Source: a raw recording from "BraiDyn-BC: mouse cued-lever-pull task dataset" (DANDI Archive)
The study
Water-restricted, head-fixed mice were trained over 15 sessions to pull a lever with the right forelimb within 1 s of a tone and hold it for a water drop, while the dorsal cortex was imaged.

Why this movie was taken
It is one of many recordings made to relate cortex-wide activity to movement and learning. It is a clip from training day 5 of an awake male, VG1-GC#63 (VGluT1-Cre::Ai162, 180 days old), with GCaMP6s in excitatory neurons, imaged through the intact skull; signals are population calcium, not single cells. Left panel: blue-excited fluorescence. Right panel: blue minus violet dF/F against each pixel's 25th percentile in the clip, -4.0% (black) to +37.7% (white); some blood-flow signal remains on vessels. Olfactory bulbs top, visual cortex bottom, left hemisphere left; the picture may be rotated or mirrored. 199 frames, 0-59.4 s, about 0.3 s each (9 raw frames averaged), so fast events blur. No scale. Tones (0.2 s): 3.8, 42.6, 58.8 s (successful pulls; water 4.3, 43.1, 59.3 s) and 12.6, 20.6 s (pulls too short). Many pulls also occur between tones; licks were logged. Load-sensor movement was highest at 14-16 and 36-40 s.

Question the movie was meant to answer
Does cortical activity change around tones, pulls, licks, water or other body movement, and if so where and when?

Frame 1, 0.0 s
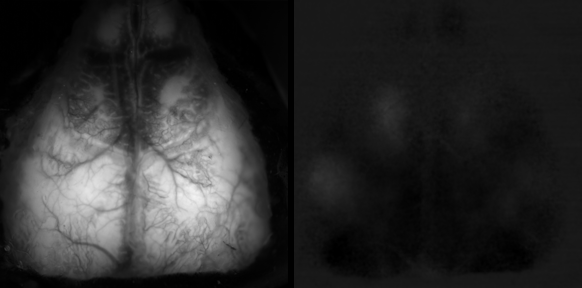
The mouse's dorsal cortex is being watched through the intact skull, from the olfactory bulbs back to visual cortex, with dark surface vessels and the midline sinus between the hemispheres. GCaMP6s sits in VGluT1-expressing excitatory neurons. When they fire, calcium enters and the indicator brightens, so each patch sums the cell bodies, dendrites and axons of many neurons, and it fades more slowly than spiking. In other mice, frontal motor areas help plan and drive limb and tongue movement, while somatosensory areas receive feedback from skin and muscle; each forelimb is controlled mainly by the opposite hemisphere. The experiment asks how these areas engage when a thirsty, partly trained animal hears a tone, pulls the lever and drinks.

Now, nearly 4 s before the first tone, the cortex is mostly quiet but not uniformly so. Excitatory populations are weakly active (about 3%) in left medial frontal cortex, probably motor, and in left lateral cortex, probably somatosensory, with much fainter right-sided counterparts. Posterior cortex, probably visual, lies below its own low-activity reference. The lever log records a pull in just this interval (0.0–0.2 s), so the left bias would suit right-forelimb use, though whisking or posture could also contribute. The bright tissue in the raw image mainly reflects indicator and illumination, not firing.

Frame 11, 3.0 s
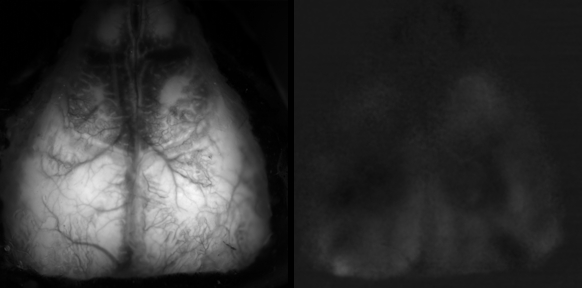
Three separate events of excitatory activity cross the cortex before the first tone, so none is a response to it. At 0.3 s and most strongly at 0.6 s, frontal cortex (about 15–20%) and a lateral strip activate together in both hemispheres, while the cortex between them and most of posterior cortex stay low. This follows the lever pull at 0.0–0.2 s, and no lick was sensed, so pulling with some face or body adjustment fits better than drinking; the symmetry means the right forelimb's own hemisphere is not acting alone.

This pattern weakens by 0.9 s, and at 1.5 s a one-sided one replaces it: right posterolateral cortex, probably whisker somatosensory, fires strongly together with a weaker right medial frontal patch. No pull or lick is logged and body movement is very low. In other mice, whisker sensory and motor cortex are strongly connected, so left-whisker contact or whisking could recruit both. The blue fluorescence brightens there equally, supporting a real calcium rise.

By 2.4 s most activity has subsided. At 2.7 s frontal cortex is briefly active again, mainly on the right (about 9%), and at 3.0 s only faint right frontal and posterior activity remains.

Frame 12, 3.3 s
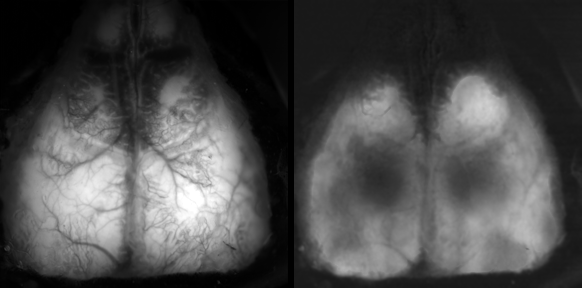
Excitatory populations across both hemispheres become active almost together, within one 0.3 s frame and before the 3.8 s tone, so the sound cannot have triggered this. Nor does the lever or the tongue explain it: no pull and no lick is logged, and the load sensor is near its lowest. Frontal motor cortex responds most (20–27%), while lateral, midline and posterior cortex also rise well above the near-quiet state at 3.0 s. A central patch in each hemisphere, probably limb or trunk somatosensory cortex, joins much less (3–8%). The olfactory bulbs do not change, and these spared regions, with the equal rise in the blue fluorescence alone, argue against a lighting shift or blood-flow correction as the main cause.

In other mice, sudden arousal and small movements recruit dorsal cortex broadly through thalamic and neuromodulatory input and long-range cortical connections. A brief arousal or face movement that the sensors miss is therefore possible, and so is a spontaneous synchronous event within the cortex. Low central activity fits a mouse whose limbs and trunk are still. Frontal cortex is about a third stronger on the right, as it was at 0.6 s, so this bias says little about the cause.

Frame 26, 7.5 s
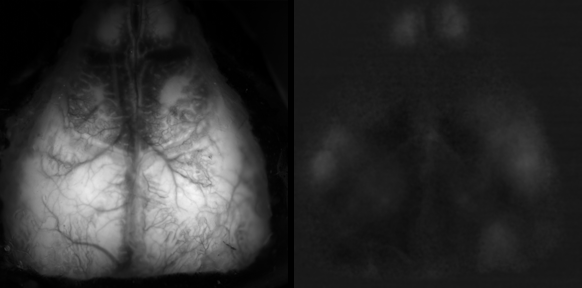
The successful trial engages a different cortical pattern from the burst before the tone. That burst halves in each frame and has largely collapsed by 3.9 s, so it does not carry into the trial. The fall is quick for GCaMP6s, but the brain image barely shifts, so the burst was probably a short, shared volley rather than movement of the brain.

The lever is pulled from 4.0 s, and the whole cortex has risen by 4.2 s, before the water at 4.3 s. Pulling and licking then continue together to 6.4 s. By 4.8 s frontal motor and central somatosensory populations are active in both hemispheres, with the olfactory bulbs. The central patches, least recruited at 3.3 s, dominate by 5.4 s (about 13%) as frontal activity weakens, then decline but outlast 6.0 s. Limb or trunk feedback from pulling, holding and adjusting posture probably drives them; bilateral symmetry argues against right-forelimb input alone. Drinking may contribute, particularly to frontal and lateral orofacial activity, while sniffing could engage the bulbs. The midline streak, which lasts for the whole bout, may be blood-flow signal.

Pulling and licking end at 6.4 s, and central activity drops between 6.6 and 6.9 s. At 6.9 s far-lateral cortex stays active and a right posterior, probably visual, patch rises; by 7.5 s all are faint.

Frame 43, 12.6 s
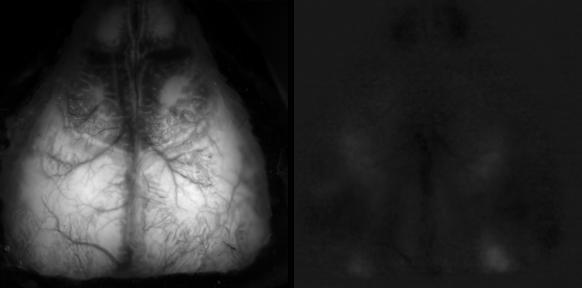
Between tones, excitatory populations throughout both hemispheres become active together and then quiet in a front-to-back order. Cortex is almost silent at 8.4 s and only slightly raised at 9.0 s, but by 9.3 s, with an uncued lever pull at 9.2 s, frontal, lateral, central and posterior areas are all raised, so no cue is needed for widespread recruitment. Posterior cortex, probably visual, is already the most active at 9.3 s (about 12%) and peaks at 9.9 s (16–19%), while frontal activity is already fading. The olfactory bulbs rise from 9.6 s. By 10.8 s frontal cortex is below its reference, leaving central-parietal and posterior activity, which largely fades by 11.7 s.

Unlike the 3.3 s burst, this one lasts over a second, includes central cortex and ends posteriorly. The pull with its limb feedback probably contributes, and no lick is sensed. Such strong visual involvement also suggests an arousal shift or changed visual input. Dark vessels suggest a smaller blood-flow contribution.

At 12.6 s the tone meets a nearly quiet cortex, with only small posterior patches, stronger on the right, and faint central ones. This frame coincides with tone onset, so they cannot be assigned to the sound.

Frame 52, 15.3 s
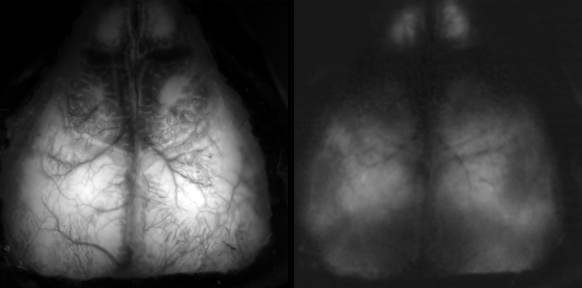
The unsuccessful trial recruits almost the whole dorsal cortex, beginning posteriorly, then narrows to a sustained central state. At 12.9 s, 0.3 s after the tone and just after the pull at 12.8 s, posterior, probably visual, patches are already intensely active on both sides (15–18%), with frontal and central cortex less so. By 13.2 s frontal motor and lateral cortex have risen too, frontal cortex more on the right. Cortex was nearly quiet at 12.6 s, so the tone may have contributed, but the short pull, licking from 12.8 to 13.7 s and body movement cannot be separated from it. The bright midline sinus and left posterior vessel mark a brief vascular or motion contribution.

Central cortex, probably limb or trunk somatosensory, rises strongly on the left by 13.5 s (about 20%), then on the right by 14.1 s. The left lead suits right-forelimb feedback; the later bilateral activity suits whole-body movement, which the load sensor puts highest at 14–16 s. Since no water came, this frontal-to-central shift, also seen in the successful trial, does not require reward.

By 15.3 s frontal activity has largely faded while central and posterolateral cortex stay active. The olfactory bulbs, rising since 13.5 s, are now prominent, perhaps through sniffing.

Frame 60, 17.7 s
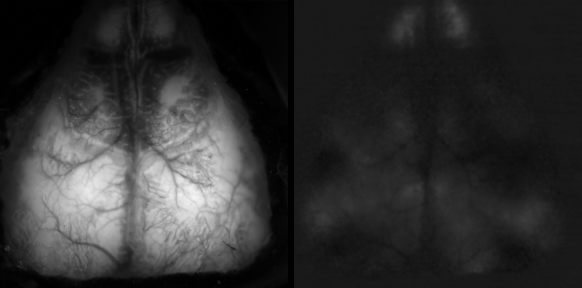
Excitatory populations in posterior cortex, probably visual and neighbouring association areas, surge in both hemispheres within one frame, then the whole cortex quiets. They are weak at 15.3 s (6–9%) but the strongest by 15.6 s (about 30%), while central cortex stays active and frontal cortex and the far-lateral edge join much less. The surge comes 3 s after the tone, with no pull or lick logged at its onset but within the strong body movement, so a direct sound response is unlikely. In other mice, movement and arousal raise visual cortical activity, which probably contributes here; a change in visual input is also possible. The spared areas and relatively dark vessels argue against a uniform lighting or blood-flow change.

Activity declines from 16.2 s, through another short pull at 16.4–16.6 s that adds no clear rise, with central and posterolateral cortex lasting longest, and is nearly gone by 17.7 s. This follows the end of peak movement, as expected if firing stops and GCaMP6s calcium signal decays. Frontal activity again ends before posterior activity, as in the uncued 9–11 s bout. The olfactory bulbs fade last and remain active at 17.7 s, trailing the central cortex by about half a second, which would suit sniffing or another process that follows body movement.

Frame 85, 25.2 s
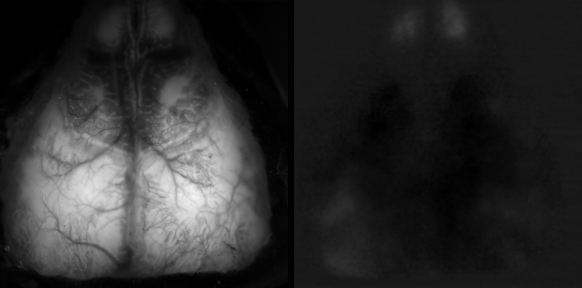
Excitatory cortex switches between two coactive patterns, separated by near-silence at 18.9 and 22.8 s. At 20.1 s, half a second before the tone and with no pull or lick logged, frontal motor and lateral, probably orofacial or whisker somatosensory, populations are weakly active in both hemispheres. A weaker posterior midline strip, probably retrosplenial cortex, joins while central cortex stays low. Whisking or another small face movement could drive it. The pattern returns about three times more strongly at 24.0 s, with a right bias, but now with an uncued lever pull at 24.0–24.3 s and a lick at 24.1 s, so it needs no tone.

At 21.0 s, just after the tone at 20.6 s and a short pull with licks at 20.8–21.2 s, frontal, lateral and posterior visual cortex rise together, most in right frontal cortex by 21.3 s. By 21.6 s central, probably limb or trunk somatosensory, populations dominate (about 15%). As in the other trials, limb and body feedback probably recruits them, though a tone contribution cannot be separated.

The olfactory bulbs stay low while activity is frontal-lateral, then rise after central cortex does, at 21.6 s and again at 24.6–25.2 s, when frontal cortex falls below reference. They therefore follow central rather than frontal activity, perhaps through sniffing that accompanies body movement.

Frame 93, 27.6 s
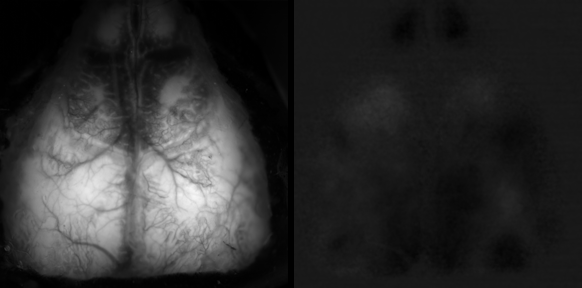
Excitatory cortex swings from a deep low to another uncued frontal-lateral burst, this one with a lever pull, then activity narrows to one right-sided area. At 25.5 s frontal, central and lateral populations in both hemispheres are well below reference, at the display floor, perhaps a shared pause in firing, though imperfect blood correction could deepen it. By 26.1 s, just after an uncued pull at 26.0 s, frontal motor and lateral, probably orofacial or whisker, cortex are strongly active (frontal 19–29%), while central and posterior visual patches stay low. No lick is sensed, so drinking is not needed for this pattern. The right frontal bias is the same as in the earlier bursts, whether or not the lever was pulled, so it does not reveal which limb moved. The small central response suggests little limb or body feedback from so brief a pull.

Frontal activity falls by 26.4 s and is nearly gone by 26.7 s, but right posterolateral cortex, probably whisker somatosensory, remains active until about 27.0 s. It resembles the 1.5 s patch, so left-whisker input may recur. By 27.6 s only faint activity remains, mainly left frontal, and the olfactory bulbs have dropped below reference.

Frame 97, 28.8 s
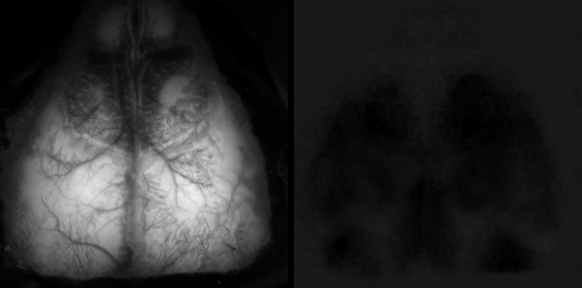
Excitatory populations fire in one brief, nearly cortex-wide burst with no tone, no lever pull and no lick logged, then fall into a shared low. Within one frame, by 27.9 s, frontal motor, lateral and posterior, probably visual and retrosplenial, areas rise together in both hemispheres (about 20%), somewhat more on the right. The central patches, probably limb or trunk somatosensory cortex, join least (4–8%), and the olfactory bulbs stay at or below reference. This closely repeats the 3.3 s burst, which also came without a pull or lick, and the relatively dark midline sinus again favours calcium over blood flow.

The same pattern then fades in place, about halved by 28.2 s and nearly gone by 28.5 s, as expected from one synchronous volley, though quickly for GCaMP6s. No central activation follows, unlike in the trials, which fits the absence of pulling and strong limb feedback. A brief arousal or face movement, or a spontaneous synchronous event, fits better. By 28.8 s frontal, lateral and posterior cortex are below reference, perhaps from reduced firing after the burst, though blood-correction error could contribute.

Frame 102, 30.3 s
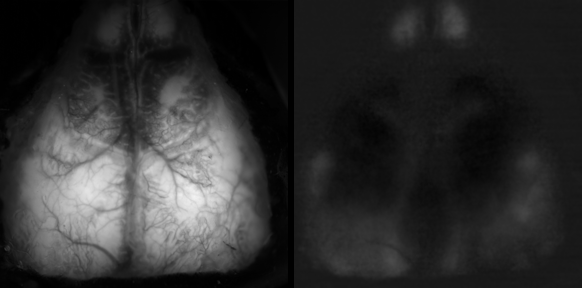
Excitatory cortex falls into a deeper shared low, then fires in a nearly cortex-wide burst stronger than that of 27.9 s, without a tone but with an uncued lever pull. At 29.1 s frontal, lateral and posterior populations in both hemispheres are well below reference; at 29.4 s, as the lever is pulled (29.3–29.8 s), all are active. This time posterior cortex, probably visual, dominates, most intensely on the left (about 35% against 20% on the right). The central patches, least active at 27.9 s, now join about as much as frontal cortex (13–14%), as limb feedback from the pull would predict. The blue fluorescence brightens as much and the major vessels stay relatively dark, favouring calcium over blood flow.

No lick is sensed, so drinking is not needed. A deep low also preceded the 26.1 s burst, which likewise came with a pull, so a pause in shared firing may often come before a self-started movement; changed visual input could explain the posterior emphasis.

Frontal activity is mostly gone by 30.0 s and frontal-central cortex is below reference at 30.3 s, leaving faint left posterior and bilateral lateral, possibly whisker, activity. The olfactory bulbs rise only from 29.7 s and keep rising as cortex quiets, perhaps through sniffing that follows the movement.

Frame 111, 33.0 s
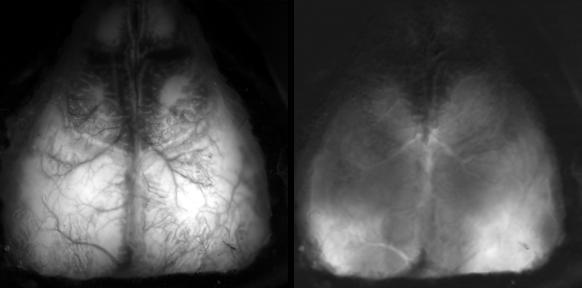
Excitatory cortex sinks into another shared low, passes through a small local event, then erupts in a posterior-dominated burst with no tone since 20.6 s, as the mouse pulls the lever. By 31.2 s nearly all dorsal cortex is below reference and the olfactory bulbs have faded, so their late activity has ended too. At 31.5 s a compact right posterior population, probably visual, fires (about 7%) with a weaker left counterpart while most other areas stay low; it is still visible at 31.8 s and decays by 32.4 s. No pull or lick accompanies it, so changed visual input or local spontaneous firing could explain it.

Posterior cortex begins to rise in the frame starting at 32.7 s, together with an uncued pull at 32.8–33.5 s, and by 33.0 s it is intensely active on both sides (about 30%), with frontal, central and lateral areas joining less. Licks follow at 33.0–33.3 s although no water is due. The blue posterior fluorescence brightens equally, supporting calcium entry; the bright midline sinus and left posterior vessel add a local vascular or motion signal there. Movement with arousal is the likeliest cause. Lows again precede a burst, but the local event and partial recovery between them argue against a simple immediate rebound.

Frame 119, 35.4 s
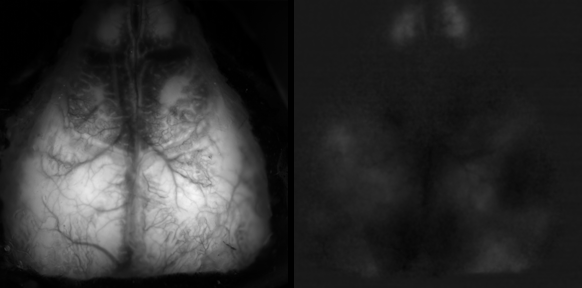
Excitatory activity passes from posterior cortex to frontal and lateral areas, then settles in central cortex, all without a tone but during and after an uncued pull that lasts to 33.5 s, with licks to 33.3 s. By 33.3 s the intense posterior, probably visual, activity has dropped while frontal motor and lateral populations have risen a little; the midline sinus is still bright, so a vascular or motion signal still contributes there. By 33.9 s the vessels are dark and central patches, probably limb or trunk somatosensory cortex, stand out in both hemispheres (16–19%), while right posterior cortex briefly strengthens again. The central patches persist through 34.5 s, first slightly stronger on the right and then on the left, as frontal activity fades.

This frontal-to-central shift resembles the trials, so it requires neither tone nor water. Limb and body feedback from the pull and the posture change after it is the likeliest drive; the changing side gives no clear sign of right-forelimb input alone. Here posterior cortex leads, so it does not always follow frontal activity.

By 35.1 s frontal cortex is below reference, and by 35.4 s most cortex is quiet. The olfactory bulbs, rising since 33.6 s after central cortex, outlast it, perhaps through sniffing.

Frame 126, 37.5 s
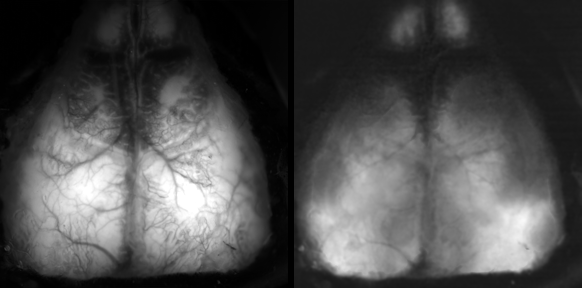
Excitatory cortex moves from another shared low into a sustained, widespread active state as the mouse pulls the lever and the load sensor's second period of strong movement (36–40 s) begins. At 35.7 s frontal and lateral areas are below reference. An uncued pull at 35.9 s and licks at 35.9–36.1 s start the rise, and at 36.0 s the midline sinus and left posterior vessel briefly brighten, so motion or blood flow contaminates the onset. At 36.3 s frontal motor cortex peaks (10–13%), and by 36.6 s the vessels are dark and central, probably limb or trunk somatosensory, populations dominate on both sides (18–19%), consistent with motor drive plus body feedback.

Frontal activity then weakens while central activity persists. Posterior and posterolateral cortex, probably visual and association areas, surges from 37.2 s and is strongest by 37.5 s (about 30%), nearly equal on the two sides, while the far-lateral edge joins less. No pull or lick is logged then, so movement-related arousal or changed visual input could drive it. The olfactory bulbs rise alongside, perhaps with sniffing.

This repeats the 13–15.6 s sequence, vessel flash included, but without a tone, so pulling and body movement probably explain much of that earlier response too.

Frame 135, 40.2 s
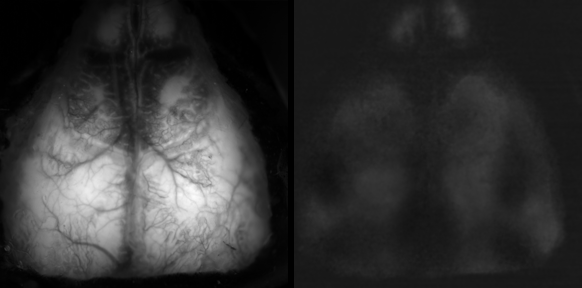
Excitatory cortex sustains its movement-linked state for about two more seconds, then shuts down as the strong-movement period ends near 40 s. Posterior, probably visual, activity eases first, falling steadily from 37.8 s, while the central patches, probably hindlimb or trunk somatosensory cortex, hold on both sides and dominate by 39.0–39.6 s. They outlast the decay expected after a single volley, so firing probably continued, driven by ongoing limb and body feedback. A mid-lateral strip, probably whisker or orofacial cortex, stays low throughout, so face movement is a less likely main driver. Dark vessels favour calcium, apart from a brief midline brightening at 38.4 s.

Between 39.6 and 40.2 s central activity collapses nearly to reference, as expected if feedback stops. In the earlier movement bout posterolateral cortex outlasted the rest; here central cortex does, so the order of shutdown varies. The olfactory bulbs stay active through 39.6 s, then dim but again outlast most cortex, leaving only faint, right-biased frontal and lateral activity.

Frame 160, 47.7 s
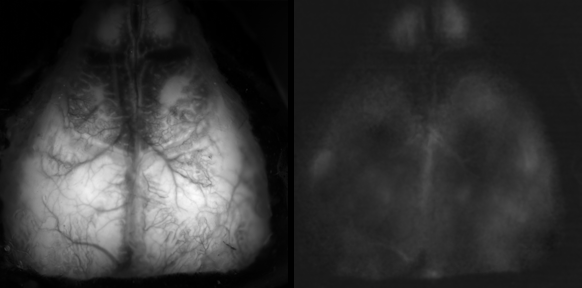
Excitatory cortex fires a strong frontal-lateral burst just before the tone, answers the second rewarded trial with sustained frontal, central and far-lateral activity, and bursts again with a later uncued pull. A weak frontal-lateral pattern is present at 41.4 s; at 42.0–42.3 s frontal motor cortex surges (17–23%) with lateral and probable retrosplenial areas, while central cortex and the olfactory bulbs stay low. No pull or lick is logged, so like the 3.3 s burst it could be spontaneous, a small face movement or possibly anticipation. It has mostly faded by tone onset at 42.6 s.

Pulling and licking start at 42.8 s and last to about 45.0 s. By 43.8 s frontal and central cortex are strongly active on both sides and the bulbs have risen, while posterior visual areas join much less. This repeats the first success; motor drive and limb feedback probably contribute, and licking and swallowing may hold up far-lateral, probably orofacial, cortex, which outlasts the bout to 45.9 s. Tone, pull and water cannot be separated here.

Cortex is nearly quiet by 46.5 s. At 47.1 s, with an uncued pull at 47.0–47.9 s and no lick, frontal, right whisker, right visual and retrosplenial areas burst together (right frontal about 22%), mostly fading by 47.7 s although the lever is still pulled. The midline sinus stays bright, pointing to residual blood-flow signal.

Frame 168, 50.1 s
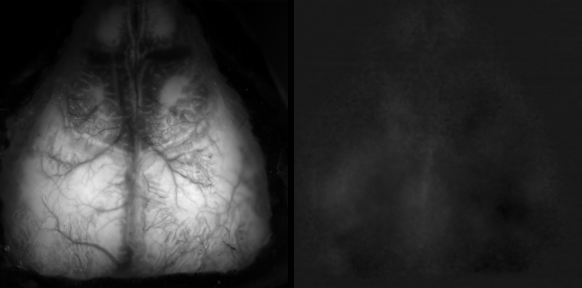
Excitatory cortex settles into a low state about 5 s after the second reward, broken only by small, local events, with no pull or lick logged after 47.9 s and little body movement. The faint frontal and right lateral activity is nearly gone by 48.0 s, and at 48.3 s frontal-lateral cortex dips below reference, mainly on the right. By 48.6 s compact populations at the far posterolateral edge, probably lateral visual areas, fire in both hemispheres, then largely fade by 49.2 s. With no tone, changed visual input or local spontaneous firing could explain them.

Left lateral cortex, probably whisker somatosensory, and a left medial frontal patch, probably motor, are also weakly active from 48.6 s and strongest at 49.5 s (about 12% and 7%), while right lateral cortex is mostly low. This mirrors the right-sided pair at 1.5 s and resembles the left bias at 0 s, consistent with linked sensory and motor areas. Right-whisker input is plausible; a lever pull is not recorded. A posterior midline area, probably retrosplenial, joins at 49.5–49.8 s.

By 50.1 s these areas have dimmed and the olfactory bulbs are nearly at reference; the persistent midline streak is probably blood-flow signal.

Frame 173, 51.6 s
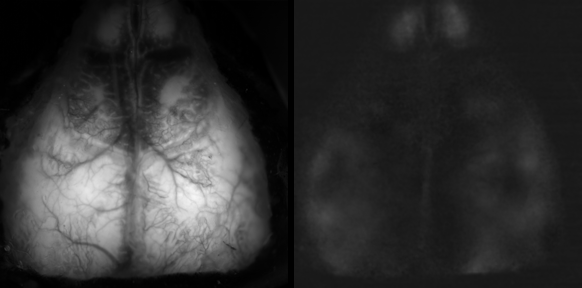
Excitatory cortex fires another synchronous, nearly cortex-wide burst, over 7 s after the last tone, as the mouse pulls the lever without a cue (50.4–50.9 s) and licks (50.5–50.9 s). From near-silence at 50.1 s, frontal motor, lateral and posterior populations are all active in the next frame, 50.4 s. Right posterior cortex, probably visual, is so strong that it reaches the display limit. Its blue fluorescence brightens equally, supporting calcium entry, although the bright midline sinus suggests a local vascular or motion signal there.

The central, probably limb or trunk somatosensory, patches join least at first (7–12%). They rise slightly by 50.7 s (11–15%) as the rest declines but never dominate, so limb feedback from this pull is modest compared with the long rewarded bouts. Motor drive and movement-related arousal fit the breadth, and a visual change may add to the posterior emphasis. The 29.4 s burst, also with a pull, was strongest on the left, so the leading hemisphere is not fixed.

Activity falls sharply from 51.0 s, after pulling and licking stop, and is nearly gone by 51.6 s, leaving faint lateral and posterior activity. The olfactory bulbs rise from 50.7 s and outlast cortex, again perhaps through sniffing after the movement.

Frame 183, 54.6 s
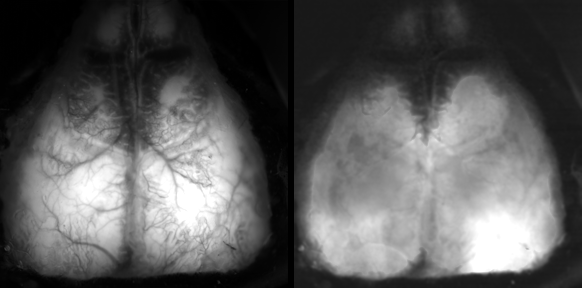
Excitatory cortex now alternates between shared lows and synchronous bursts about two seconds apart, at 50.4, 52.5 and 54.6 s, and each burst comes with an uncued lever pull (50.4, 52.5 and 54.4 s), so the rhythm is at least partly that of the animal's own pulling. By 52.2 s frontal, lateral and much of posterior cortex are below reference. At 52.5–52.8 s frontal motor, right posterolateral and midline, probably retrosplenial, populations fire together while the central patches join less, and no lick is sensed. Frontal activity fades first, right posterolateral activity persists at 53.1 s, and a frontal-lateral low returns by 53.7–54.0 s.

Cortex rises again at 54.3 s, and by 54.6 s, with the pull of 54.4–54.9 s and licks at 54.6–54.8 s, activity is stronger and broader, now including central cortex (18–22%), and right posterior cortex, probably visual, reaches the display limit. Its blue fluorescence brightens equally, supporting calcium entry; bright vessel edges and midline mark a local vascular or motion signal. Fluctuating arousal may set both the pulling and the bursts; the right posterior bias could reflect changed visual input.

The olfactory bulbs are low at 52.5 s, rise by 53.1 s and outlast cortex, again lagging the burst.

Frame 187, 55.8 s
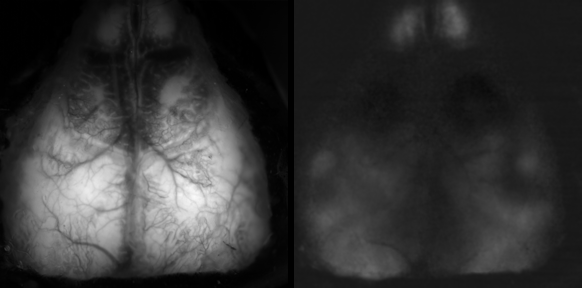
Excitatory cortex winds down from the 54.6 s burst in two phases: a sharp drop, then a slower, front-to-back retreat. Right posterior, probably visual, activity loses its intense peak by 54.9 s, falling from about 37% to 22% within a frame as the licks end (54.8 s) and the lever is released (about 54.9 s). The fall is steep for GCaMP6s, which suggests that the peak was one short, shared volley riding on longer-lasting activity. The vessels are dark again by 55.2 s, so the remaining broad signal is more likely calcium.

Frontal motor activity fades through 55.5 s and is below reference at 55.8 s, while central patches, probably limb or trunk somatosensory, dim more slowly. Posterolateral cortex lasts longest on both sides, with a small lateral patch in each hemisphere, possibly orofacial, that on the left peaks only at 55.2 s. Between them a mid-lateral area, probably whisker cortex, goes quiet early. This decline outlasts that of the 27.9 s burst, which came without a pull or lick, so some firing probably continued here, perhaps from body or face feedback after pulling and licking.

The olfactory bulbs brighten as cortex quiets and stand out at 55.8 s, again about half a second or more behind cortex, as sniffing after the movement might produce.

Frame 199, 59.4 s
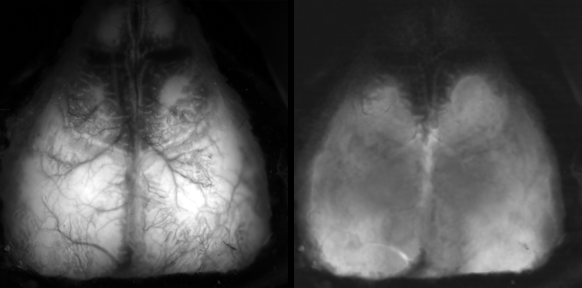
Excitatory cortex goes from a deep shared low into a nearly cortex-wide response in the third rewarded trial. At 56.4–57.0 s frontal, central and lateral populations are well below reference while the olfactory bulbs fade. At 57.6–57.9 s a modest frontal-lateral pattern returns before any tone, with small posterior patches and no pull or lick; it weakens at 58.2 s. At tone onset, 58.8 s, most cortex is low again, though posterior patches, probably visual, are active on both sides, too early to be assigned to the sound.

At 59.1 s, just after pulling and licking start (59.0 s) and mostly before the water at 59.3 s, posterior cortex is already intensely active (about 25%) with frontal and lateral cortex following (9–13%). By 59.4 s frontal motor, lateral and especially posterior populations are strongly active in both hemispheres, with central cortex joining less (about 12%). Tone, pull, licking and movement-related arousal may all contribute. Because the rise begins before the water and a similar posterior-first pattern followed the unrewarded tone at 12.6 s, reward is an unlikely main cause. The bright midline sinus and left posterior vessel add a local vascular or motion signal. The clip ends before any central phase could appear.

